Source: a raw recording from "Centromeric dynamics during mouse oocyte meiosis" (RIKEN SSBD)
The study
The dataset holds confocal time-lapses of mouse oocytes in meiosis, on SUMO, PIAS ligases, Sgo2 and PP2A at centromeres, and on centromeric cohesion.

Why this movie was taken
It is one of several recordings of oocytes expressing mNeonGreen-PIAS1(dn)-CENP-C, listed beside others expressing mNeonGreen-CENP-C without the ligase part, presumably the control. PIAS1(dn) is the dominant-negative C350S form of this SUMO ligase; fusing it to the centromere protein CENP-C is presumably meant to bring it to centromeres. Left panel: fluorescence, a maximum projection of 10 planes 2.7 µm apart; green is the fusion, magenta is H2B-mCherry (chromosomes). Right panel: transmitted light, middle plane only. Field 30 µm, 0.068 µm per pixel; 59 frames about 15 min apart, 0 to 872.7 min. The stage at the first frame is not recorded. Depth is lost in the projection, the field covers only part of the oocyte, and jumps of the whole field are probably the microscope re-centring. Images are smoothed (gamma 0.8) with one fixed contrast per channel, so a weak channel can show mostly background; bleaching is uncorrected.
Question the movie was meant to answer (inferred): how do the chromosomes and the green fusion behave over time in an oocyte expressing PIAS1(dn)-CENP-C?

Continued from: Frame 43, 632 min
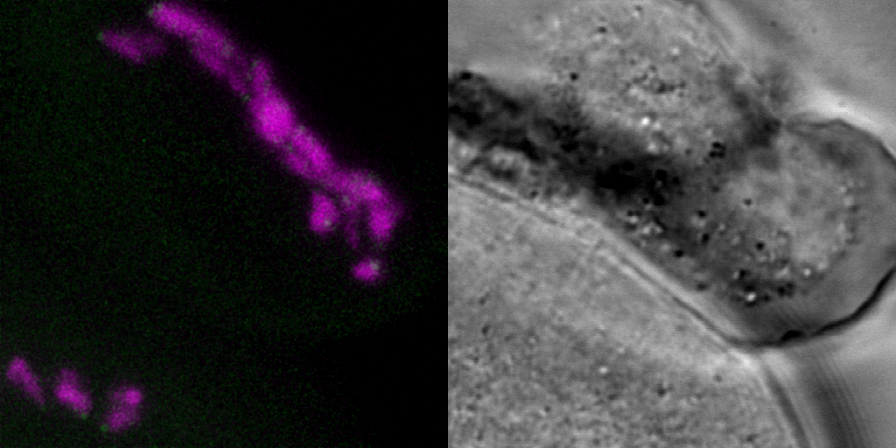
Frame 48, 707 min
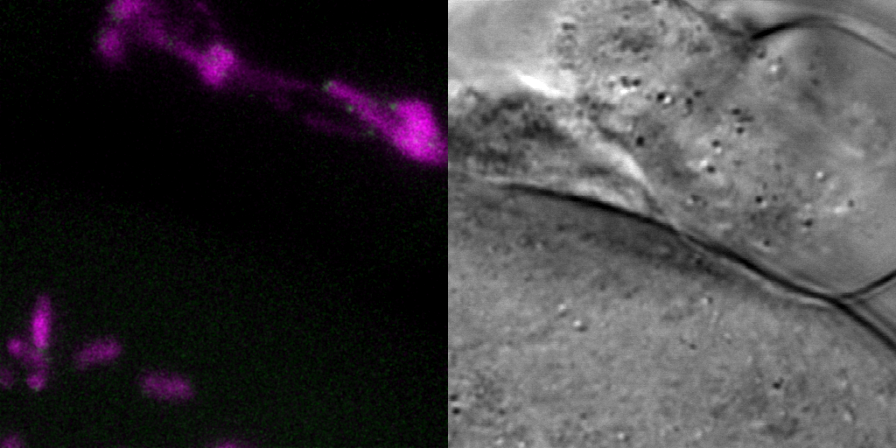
The polar body is still deforming, and its chromosomes are being drawn into unequal clumps joined by thinning chromatin. The fold does not pinch off the lobe: the dark band crossing it at 647 min fades by 677 min, and granules occupy the enlarged lobe. By 707 min a dense mass lies in the lobe, with faint H2B strands beneath the fold, suggesting that chromosomes are entangled or adhering as they are stretched. Cortical contraction and flow still fit best; an anaphase-like separation deserves some weight, but no two ordered sets are visible.

The polar body has also lost most of its unbound fusion. The haze in its cytoplasm, similar to the oocyte's at 436 min, is down to roughly a tenth to a fifth of it by 707 min, while foci stay bright on its chromatin and the oocyte keeps its haze. A degenerating polar body, breaking the protein down or leaking it, would fit both this loss and the shape changes, though neither is proved.

The oocyte's chromosomes are genuinely scattered: at 662-677 min about a dozen condensed bodies spread over at least 18 by 13 µm and shift between frames. The row at 632 min was therefore not the edge of a tight meiosis II plate. Premature sister separation, perhaps from weakened centromeric cohesion, could explain this, as could a defective spindle with sisters still paired. Faint PIAS1(dn)-CENP-C foci mark an end of several rods, but they are too weak, and the count too incomplete, to decide.

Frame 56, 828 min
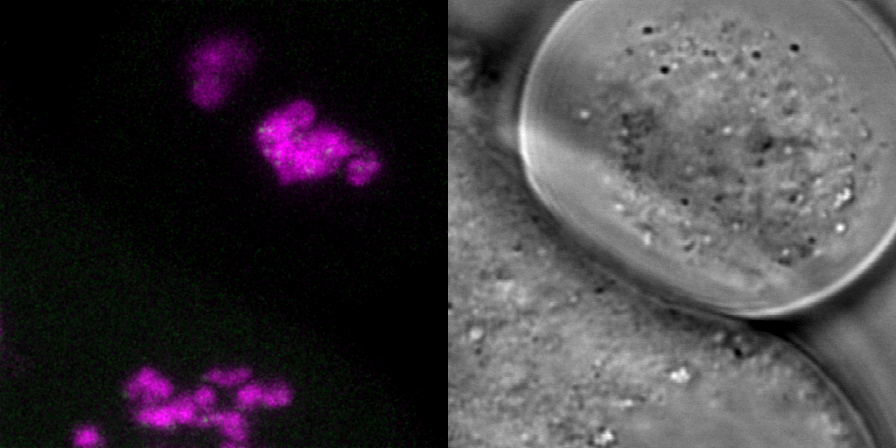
The polar body has stopped stretching and rounded up, and its chromosomes have drawn together. At 722 min a chromatin strand still linked its clumps, about 12 µm apart at 737 min. By 752 min the lobed outline had become smooth and the strand had mostly gone, leaving a compact mass and a small, fainter clump about 8 µm away; some chromatin lay outside the field. By 828 min a lobed mass and a fainter one lie about 7 µm apart in a single body about 25 µm wide. Relaxing cortical tension probably let the stretched chromatin recoil. The unequal masses have no membrane between them, so the anaphase-like reading I raised at 707 min now looks less likely. The cytoplasm around them stays nearly empty of fusion while foci still mark the chromatin, so the bound pool outlasts the soluble one, as in a polar body that is degenerating or no longer making protein.

The oocyte's chromosomes only partly regroup. Short rods spread widely at 752 min crowd together by 767-782 min, with outliers left, and at 828 min still form an irregular cluster. Weak microtubule capture could gather them without stable alignment; an adjoining granule-poor patch may be spindle. Simple rods, several with one faint focus at an end, could be single chromatids, but overlap, incomplete counts and faint PIAS1(dn)-CENP-C foci leave sister separation unproven.

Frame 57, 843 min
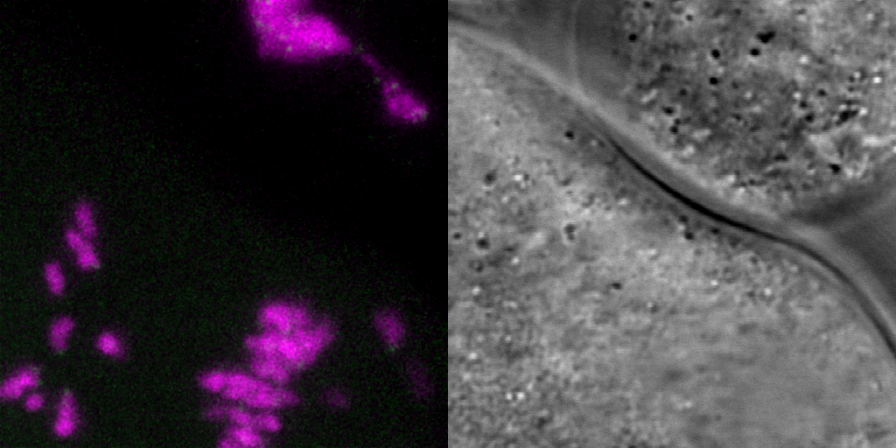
The oocyte's chromosomes are now sorting into a plate-like group and a scattered remainder, which suggests that a meiosis II spindle captures some but cannot align all of them. About 9-10 µm of a column of crowded rods is visible, many lying crosswise, within a granule-poor patch that is probably spindle. Roughly eight short bodies, each about 2 µm long, lie in the granular cytoplasm on one side, and a few faint ones on the other. The shift brings more of the set into view, but some bodies have also changed position relative to the polar body contact, through chromosome movement or oocyte rolling. Single chromatids, unable to biorient, could behave this way, but so could intact pairs on a poor spindle. PIAS1(dn)-CENP-C foci are too faint to decide.

In the polar body, the small chromatin lobe has pulled to about 8 µm from the main mass, on a thin strand bearing faint foci. The recoil I described at 828 min was therefore not final; cortical flow or residual microtubules may be stretching it again.

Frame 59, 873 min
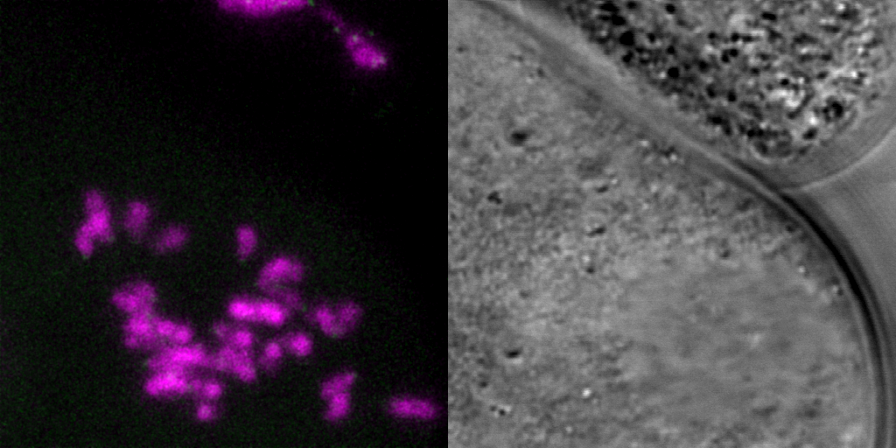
The oocyte's chromosomes fail to hold the plate-like group I described at 843 min. By 858 min the column has opened into a loose slanted band with short rods and dots on both sides. By 873 min the set is an irregular cluster with outliers, spread over about 24 by 16 µm. Many bodies lie in or beside the granule-poor patch, so spindle microtubules probably still move them without stable biorientation. A plate turning from edge-on to face-on could explain some of the spread, but not the far outliers. No two ordered sets form, so this is not a normal anaphase II.

Roughly 24-29 bodies are distinguishable, many simple and small, and overlap probably hides more. An oocyte that kept every sister pair after an equal first division would show 20, so at least some sisters have probably separated early. In mouse eggs, losing the cohesin Rec8 likewise lets microtubules scatter single chromatids (PMC9858517). Faint PIAS1(dn)-CENP-C foci, and bodies that may be counted twice along a bent rod, still prevent proof.

Two other oocytes expressing this fusion also scatter after meiosis I, so the failure recurs. Three expressing CENP-C alone never left meiosis I, so they cannot show whether it depends on PIAS1(dn).

In the polar body, the thin chromatin strand and its foci persist without clear further stretching. Recording ends with both visible sets condensed and no nuclei re-formed.

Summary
In meiosis I, homologues held together by arm cohesin are pulled apart, while protected centromeric cohesin keeps sisters paired for meiosis II. This oocyte begins in prophase with the fusion mostly in the cytoplasm (0 min), and loses its nuclear envelope by 15 min. Its chromatin condenses into separate bodies by 60 min. The fusion coats whole chromosomes from 30 min, fades from arms after 45 min, and concentrates in centromere-like foci from 75 min.

From about 120 to 361 min, bivalents are stretched on a probable bipolar spindle, in a shifting belt that never forms a visibly tight plate. Homologues separate between 376 and 391 min, with foci on the poleward sides (406-436 min), and cytokinesis divides the cell, leaving a large presumed polar body. Neither visible set rebuilds nuclei.

Polar body chromosomes disperse (497-572 min), then stretch and gather as that cell changes shape and its cytoplasm loses the fusion. The oocyte's chromosomes are scattered by 662-677 min, briefly form a plate-like group at 843 min, and are scattered again by 873 min.

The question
The movie answers the question partly. It shows the behaviour well: the fusion moves from arms to probable centromeres (45-120 min), and with it there, bivalents stretch toward both poles (241 min) and homologues separate (391 min). PIAS1(dn)-CENP-C therefore does not block meiosis I in this oocyte. The later chromosomes fail to hold a meiosis II plate (662-873 min), the clearest abnormality. About 24-29 bodies at 858-873 min, more than the 20 expected of intact sister pairs, make premature sister separation the likelier cause, though a faulty spindle may contribute and faint foci prevent proof.

Two other oocytes with this fusion also divided and then scattered their chromosomes, so the outcome recurs. Three CENP-C-only oocytes stayed in meiosis I to the end of their recordings. They show a difference in division, but not whether CENP-C alone causes an arrest or PIAS1(dn) relieves one, and they offer no meiosis II for comparison.

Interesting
1. The fusion waits in the cytoplasm, coats chromatin after envelope breakdown, then leaves arms but stays at probable centromeres (0-120 min). From 45 to 75 min the arm coat loses more than half while the foci do not dim, so bleaching is not the reason. CENP-C alone also coats chromosomes briefly, so its own weak arm binding probably loses to centromere affinity as CDK1 activity rises. I am confident of the redistribution, not of its cause. Photobleaching recovery with CENP-C binding or CDK1-site mutants would test it.

2. The polar body is large (at least 28 by 20 µm at 466 min). The spindle lay parallel to the nearest cortex, and in other mouse oocytes such spindles cleave almost symmetrically unless they migrate and protrude after anaphase onset (PMC6168559). Size is fairly certain, mechanism probable. Whole-cell imaging with spindle and actin markers would test it.

3. The polar body's cytoplasm loses most of its fusion between about 466 and 707 min, while foci stay on its chromatin and the oocyte's haze persists. Degeneration, leakage or ended protein synthesis could cause this, and degeneration might also explain the folding at 602-752 min. The loss is clear, the cause a guess. A membrane-integrity dye and a second soluble reporter would test it.

